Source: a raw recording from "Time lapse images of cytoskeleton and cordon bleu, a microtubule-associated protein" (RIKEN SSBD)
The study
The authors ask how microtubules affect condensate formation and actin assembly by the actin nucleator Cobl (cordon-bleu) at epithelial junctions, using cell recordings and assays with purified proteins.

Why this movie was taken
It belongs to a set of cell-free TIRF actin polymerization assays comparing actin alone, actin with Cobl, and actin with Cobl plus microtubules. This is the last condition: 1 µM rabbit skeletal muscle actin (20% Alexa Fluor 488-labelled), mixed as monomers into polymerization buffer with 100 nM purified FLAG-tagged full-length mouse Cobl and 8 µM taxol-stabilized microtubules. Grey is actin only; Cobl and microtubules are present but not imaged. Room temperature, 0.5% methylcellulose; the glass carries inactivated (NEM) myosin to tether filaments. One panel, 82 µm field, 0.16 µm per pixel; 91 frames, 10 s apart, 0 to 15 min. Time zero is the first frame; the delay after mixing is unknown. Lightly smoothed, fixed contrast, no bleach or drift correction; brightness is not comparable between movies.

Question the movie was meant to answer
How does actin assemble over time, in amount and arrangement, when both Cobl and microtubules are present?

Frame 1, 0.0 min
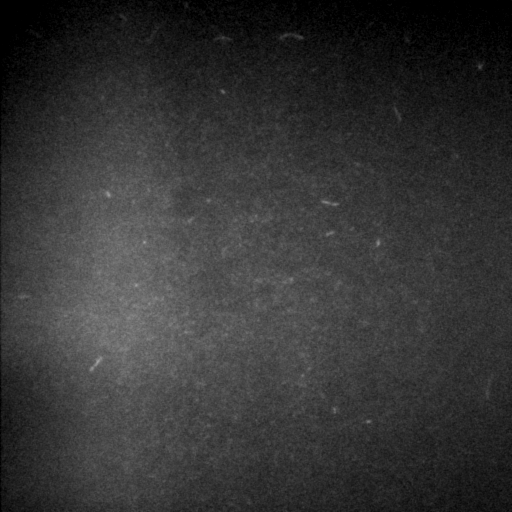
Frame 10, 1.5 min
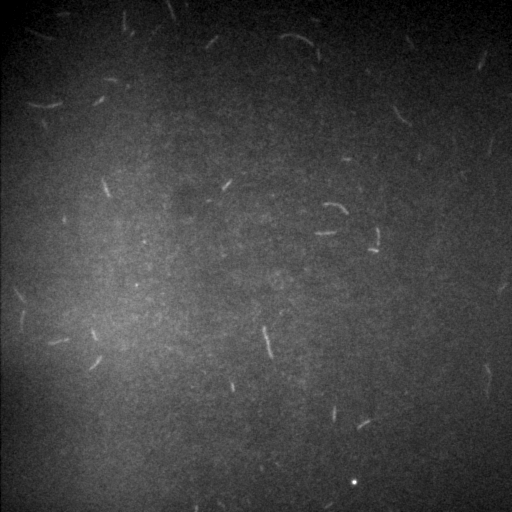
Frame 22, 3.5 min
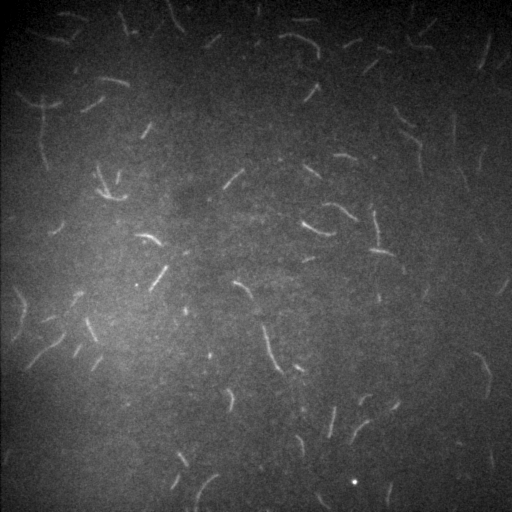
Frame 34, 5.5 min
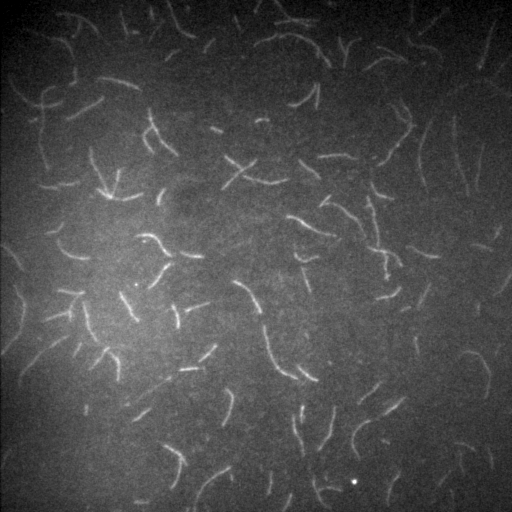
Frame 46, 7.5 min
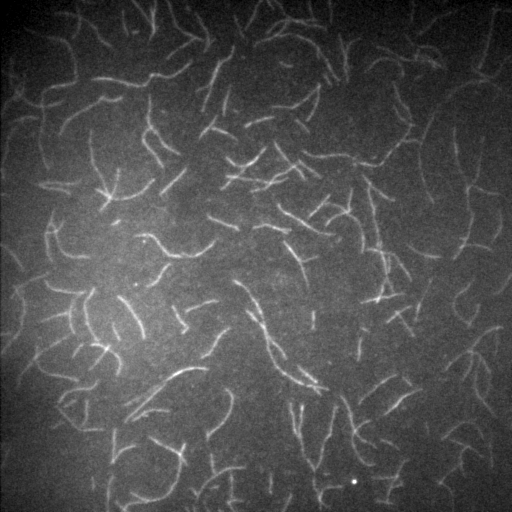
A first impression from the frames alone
A speck present from the first frame lies beside the site that later becomes an actin hub. A faint fixed speck is visible left of centre from frame 1. A filament lands next to it by about 3.0 min, and another strand comes to run through the site by 8.5 min. The straight bundle arrives with its left end there at 9.5 min, a curled multistranded piece follows at about 9.8 min, and filaments radiate from the node after about 12.3 min. By eye, the speck lies within roughly 1 µm of the node. Repeated arrivals at one point would fit a sticky organiser, for example a Cobl-actin cluster or condensate, a microtubule end, or a patch of NEM-myosin. A second persistent speck a few micrometres below gathers no comparable hub, so either the specks differ or the match is chance. The notes describe the bundle and node but not the earlier speck.

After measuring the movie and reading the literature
Early speck is near, not at, actin hub
In the one actin hub examined, filaments converge at a crossing of two filaments about 1 and later 1.6 micrometres from a dot present since the start, and of 63 such dots in six movies 18 were never touched by a filament, so the dot is more likely a neighbour than the cause, although some brighter dots may be weakly sticky.

Does a faint dot visible from the first frame organise the actin hub that appears beside it after about 9.5 min? The decisive tests, labelled Cobl and microtubules, cannot be run on this recording. What follows concerns one hub, with 63 dots in six movies as comparison.

The dot is real, point-like and on the sample: its twin moves by about the measured drift. The order of arrivals is as described.

The match in position is loose. The first filament, arriving at 3.0 min, never joins the dot. It passes about 0.65 um away, then lies 1 um off from f24 to f50 with both clearly resolved. The strand of frame 51 crosses that filament near (146,234) px and then runs over the dot. The bundle of frame 58 ends at the crossing, and later arms radiate from there. The node is 0.8-1.2 um from the dot at first and 1.5-1.8 um at the end. The simplest reading is that two strands cross and further filaments are captured there. Methylcellulose at this concentration can bundle actin unaided; that it does so here, and that myosin tethers the first filament, is inferred.

Several measurements favour the dot. It had three arrivals within about 1 um, more than its local controls, and ranks at the 96th-97th percentile for late occupancy and early contact. The frame-51 strand looks steadiest where it crosses the dot, although an artificial dot elsewhere gives nearly the same steadiness.

Yet the coincidence is not rare: with eight dots and the twenty brightest nodes, one pair this close arises in 23% of random placements. Over 63 dots mean percentiles are 0.53-0.56 (SE 0.036), and 18 of 63 are never touched. The averages could hide a sticky minority: 9 of 63 exceed the 95th percentile for late occupancy, against 3.2 expected. The arm test does detect true nodes (0.88).

Brighter dots were connected to filaments more often than expected (13 of 24 against 7.4, p=0.009), with the cut-off chosen afterwards and no condition significant alone. In replicate MT3 a filament grew into a dot that became the centre of several arms; Cobl-only movie 2 has similar cases. In actin alone 2 of 3 bright dots were touched, so Cobl or microtubule dependence is not shown. Surface-bound actin seeds or generic stickiness would fit, untested.

Projection in the TIRF layer and smoothing could make the strand seem to touch the dot, but not the resolved 1 um gap. The source paper could not be read.

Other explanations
(a) The speck weakly anchors the f51 strand and so contributes indirectly: about 20%. For: ridge 0.1-0.2 um away and low lateral motion; 3 arrivals within 1 um; excess among bright specks. Against: synthetic specks mimic the low motion; the bundle and later arms meet elsewhere.
(b) A Cobl-actin cluster or condensate organises this hub: about 5%. For: speck-centred cases in MT3 and cobl2; Cobl+MT 5 of 6 bright specks touched (3.0 expected, p=0.088). Against: Cobl not imaged; the twin speck is inert; actin alone 2 of 3 touched; cobl3 1 of 8.
(c) Microtubule end: about 2%. Not imaged; touched specks occur without microtubules.
(d) NEM-myosin patch spanning speck and crossing: about 3%, untestable here.
(e) Hot pixel, splice or drift: effectively excluded for the two specks.
Projection and sampling: TIRF collapses a thin layer, so the strand 'through' the speck may pass just above it; at 10 s per frame arrival paths are unseen. Smoothing, gamma and saturation (526 saturated pixels in the last frame) can shift the late node by about 0.2 um. They could blend speck and strand, but would not create the early 1 um gap, which is seen with both objects resolved in f24-50.

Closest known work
Nearest opened: PMC2443286 (passages): methylcellulose above about 0.2% reorganises actin into bundles, a bundle network at 0.5%. Same: 0.5% methylcellulose, bundles with no added crosslinker. Differs: bulk gels at 9.5 uM actin; no specks, tethers or Cobl. Nothing is left as an established new result; only an unproven hint that some bright specks are sticky.
PMC3281059 (passages): bundles in TIRF motility assays from methylcellulose and Mg2+ without crosslinkers. Differs: Arp2/3 and nanofibers or beads, no early specks.
PMC4559358 (passages): Cobl and Ca2+/calmodulin; the words searched returned no passage on TIRF specks or hubs.
PMC6195624 (passages): cingulin at microtubule cross points; different protein and assay.
PMC10367440 and PMC9239687 (search openings only): condensates as microtubule aster or nucleation centres; analogy only.

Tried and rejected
Hot pixel, drift and repeated-frame artefacts. Low strand motion at the speck as proof of pinning: synthetic specks mimic it. A first metric over 58 specks gave a seeming excess (mean percentiles late 0.612, landings 0.566, brightness 0.646, early 0.608; SE 0.038), but bright specks could count as filaments; with filaments at least 14 px long required, late fell to 0.556. Landing counts were not recomputed with the stricter mask, so the reader's landing test is only partly done. In the hub-speck coincidence test ctrl1 gave 3 of 20 (p=0.004), each only about 3 px from its speck and probably the bright specks themselves (inference); the other five movies gave p=0.07 to 1. Failed script: a check.

